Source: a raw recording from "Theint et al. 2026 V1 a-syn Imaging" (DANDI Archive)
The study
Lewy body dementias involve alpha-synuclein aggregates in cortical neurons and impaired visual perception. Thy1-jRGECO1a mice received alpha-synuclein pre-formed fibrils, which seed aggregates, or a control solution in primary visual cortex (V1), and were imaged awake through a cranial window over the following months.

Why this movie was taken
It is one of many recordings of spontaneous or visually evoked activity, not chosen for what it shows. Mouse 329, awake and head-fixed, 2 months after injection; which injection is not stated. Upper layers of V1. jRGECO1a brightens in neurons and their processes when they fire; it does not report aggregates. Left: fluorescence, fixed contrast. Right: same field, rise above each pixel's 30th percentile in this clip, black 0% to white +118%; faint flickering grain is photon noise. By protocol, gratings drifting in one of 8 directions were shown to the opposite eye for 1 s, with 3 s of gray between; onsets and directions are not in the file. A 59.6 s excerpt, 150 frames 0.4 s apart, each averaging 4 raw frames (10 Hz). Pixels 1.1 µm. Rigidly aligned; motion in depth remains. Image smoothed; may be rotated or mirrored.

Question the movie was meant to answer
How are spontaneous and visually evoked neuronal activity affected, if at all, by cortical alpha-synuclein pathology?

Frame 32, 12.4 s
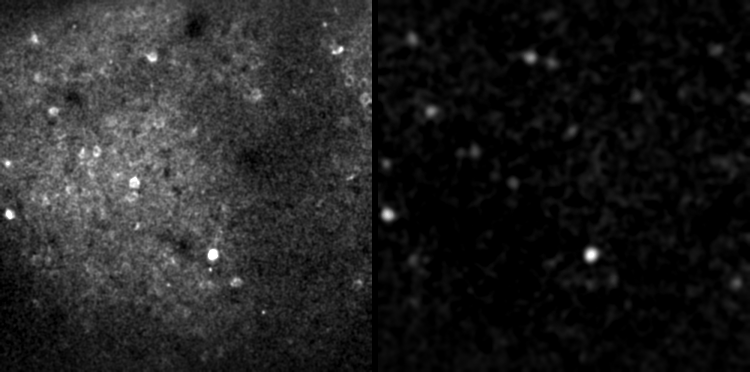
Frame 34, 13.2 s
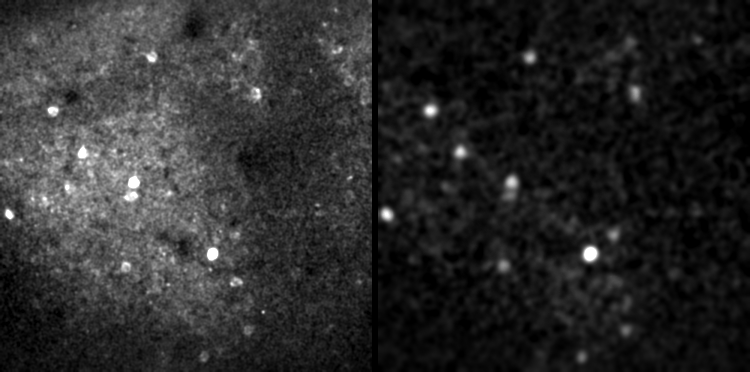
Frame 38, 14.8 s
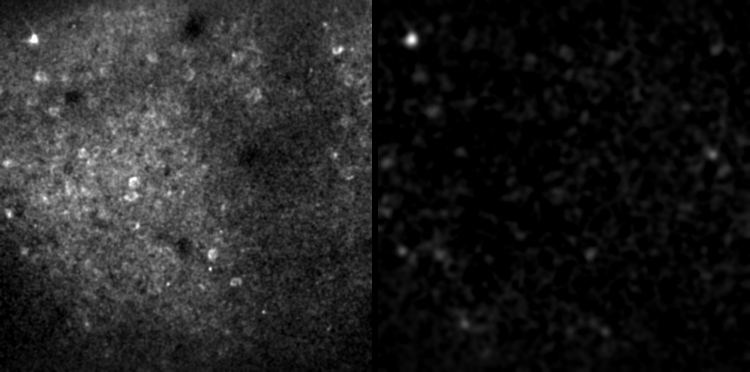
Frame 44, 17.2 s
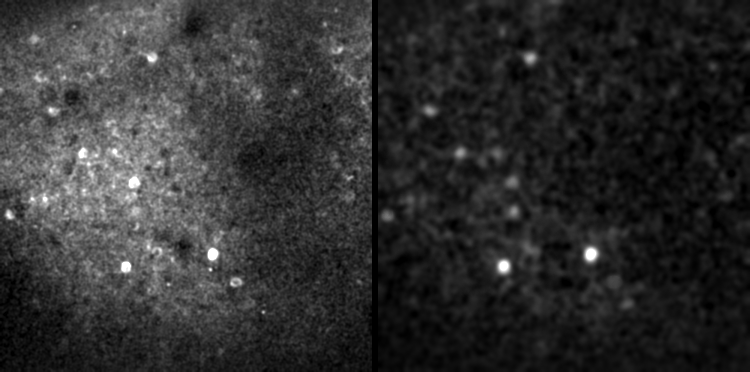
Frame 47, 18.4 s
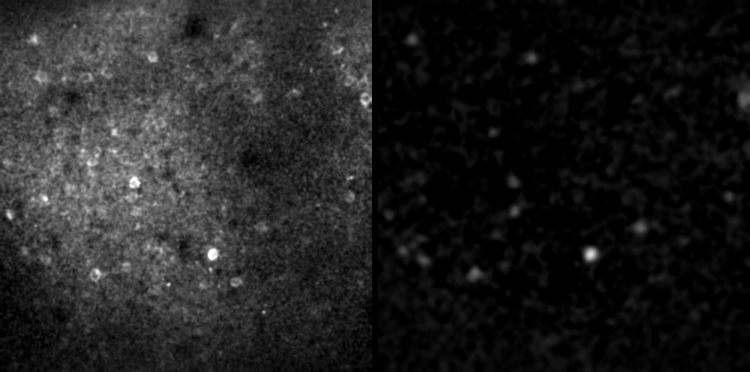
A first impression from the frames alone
Recruited ensembles appear to return after 32 s, with similar membership and order, as if the eight gratings ran in a fixed sequence. Seen by eye: recruitments 32 s apart look more alike than adjacent ones. At 13.2 and 45.2-45.6 s the upper-gap cell, one ring-pair member, the lower-gap neuron and the same cell further below fire. At 17.2 and 49.2 s the lower-gap and lower-patch neurons dominate. At 9.2-10.0 and 41.2-42.0 s the upper apposed soma and the same upper-field soma are active, and the same left-patch soma stands out 0.8 s after the slot. At 25.2-26.0 and 57.2-58.0 s a lower-left cell, the upper-field soma and then the second lower-patch neuron appear. The four weak slots also form pairs 32 s apart. Established: many V1 cells are direction- or orientation-tuned. Inference: eight directions at 4 s each would repeat at 32 s, so relative stimulus order, and perhaps single-trial reliability, might be recovered from a file with no stimulus log. The repeats are imperfect: the lower-gap neuron is much weaker at 57.2 than at 25.2 s, and some members recur at other lags.

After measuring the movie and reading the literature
Hidden stimulus order shows in repeating cell patterns
In a mouse's visual cortex the set of neurons that lights up every 4 seconds tends to come back after 32 seconds, and partly after 16 seconds, as expected if eight moving-stripe directions were shown in a repeating order, although the file holds no record of the stimuli.

Two tests the claim needs could not be run: comparison with a stimulus log, and reading the paper's Methods. A third went against a general claim: only 2 of 5 grating movies show the repeat.

Neurons in primary visual cortex prefer particular stripe orientations and sometimes one drift direction. If eight directions come one every 4 s in a repeating order, the same cells should return after 32 s. If the order also steps round the circle, a similar set returns at 16 s (opposite direction, same orientation), and the least similar at 8 and 24 s (orthogonal).

In this movie evoked responses peak at 1.2, 5.2, 9.2 s and so on. Patterns of 90 somata correlate at +0.30 for 32 s (6 of 7 pairs positive), +0.17 for 16 and 48 s, -0.20 for 8, 24 and 40 s, -0.11 at odd lags; none of 20,000 shuffles reached the 32-s value. The similarity is present at 0.8-1.6 s after the slot start and gone in the gray interval. It survives removing ten top cells, dropping detrending, dropping neuropil subtraction, and replacing cells by 900 plain tiles. But only 15 of 90 cells repeat individually, some named cells are unspecific, and firing order within a slot does not repeat measurably.

Processing is an unlikely cause. Averaging four raw frames and excerpting 60 s lower time resolution and leave under two cycles, but cannot create an eight-slot pattern; a spontaneous movie processed alike is negative. The analysis's own 30-s median filter was the main worry, and the result is unchanged without it.

Mouse 306 gives the same curve (+0.36, +0.15, -0.30). Mice 13 and 909, and mouse 329 a month later, do not, although this movie's patterns implanted in them at full strength were found in 30 of 30 trials. Their order may have differed, or their patterns may be weaker.

Best explanation: a repeating sequence of eight gratings acting on ordinary tuned cells. Of 5,040 possible orders, 16 tie as the best fit in both mice, four of them constant-step. That gratings cause the repeat is inferred; the exact order is not resolved.

Rotating grating sequences in V1, label-free stimulus ensembles and tuning in this mouse line are published. What is left is a fact about two files: their relative stimulus order is partly recoverable, and direction may be tied to stimulus history. Nothing follows about alpha-synuclein.

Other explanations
1. Randomised directions with chance resemblance: rejected for two movies; 0 of 20,000 shuffles and 0 of 4,000 with the maximum over ten phases. About 2%. It remains possible for the three movies without a repeat.

2. Slow internal rhythm (arousal, infra-slow ensembles): predicts repeats in the gray interval and in spontaneous activity; both negative. About 2%. Running and pupil are not in the file, so this is not directly tested.

3. Response strength, neuropil or motion: vectors mean-centred per slot; neuropil alone gives lag 8 of 0.06 (p=0.13) here but 0.14 (p=0.006) in mouse 306, so neuropil may carry a weak copy there. Total strength repeats here (0.57) but not in mouse 306 (-0.12). Motion in depth cannot be excluded pixel by pixel but would have to follow an eight-slot cycle. About 1%.

4. A few reliable cells: survives removal of the top ten and all half-splits.

5. A four-item cycle (16 s): lag 8 exceeds lag 4/12 in mouse 306 (p=0.02), not significantly here (p=0.11). About 3%; the stated protocol has eight directions.

6. A repeating but arbitrary order of eight: explains lag 8 but not lags 2 and 4; only 16 of 5,040 orders do. About 6%.

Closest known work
PMC9981605 (passages opened): mouse V1 two-photon imaging with gratings that either varied randomly or rotated in 30-degree steps; orientation-selective cells and history effects of a rotating order are described. Same: tuned V1 cells under a rotating sequence. Different: order known, different step and timing, and asks about expectation.

PMC11015011 (passages opened): awake mouse V1, activity vectors clustered by similarity without stimulus information, then matched to eight grating directions; small trial-to-trial variability. Same: stimulus-specific ensembles found label-free. Different: random repetitions, timestamps available, order not inferred.

PMC6181368 (passages opened): Thy1-jRGECO1a V1 cells tuned to eight directions; anesthetised, stimuli known.

PMC10959658 (passages opened): circular V1 population structure for rotated stimuli; known random angles.

PMC8397766 and PMC5519560 (search abstracts only): stable grating responses across sessions; reliable neuropil responses.

Left as new: only the relative order for two unlogged recordings, a fact about the dataset and not about biology.

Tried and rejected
Per-frame lag profile: broad (top lags 15.6-18 and 31.2-31.6 s; z at 32 s only 1.1) because evoked and gray frames were mixed. Within-slot latency order: not supported. Neuropil scalar: lag-8 r 0.52 here, -0.69 in mouse 306. Other periods of 3, 5, 6, 7, 9, 10, 11 slots: all negative; 12 slots 0.02-0.05. Fixed 8-order in mice 13, 909 and 329 at 3 months over all phases, with 90 and 45 cells: all p at or above 0.12; uncorrected single-lag hits at lags 1, 4 or 5 in these movies (p 0.01-0.05) did not survive. First draft claimed a constant step at 90%; enumeration showed 12 non-constant orders tie with it, so it was narrowed.

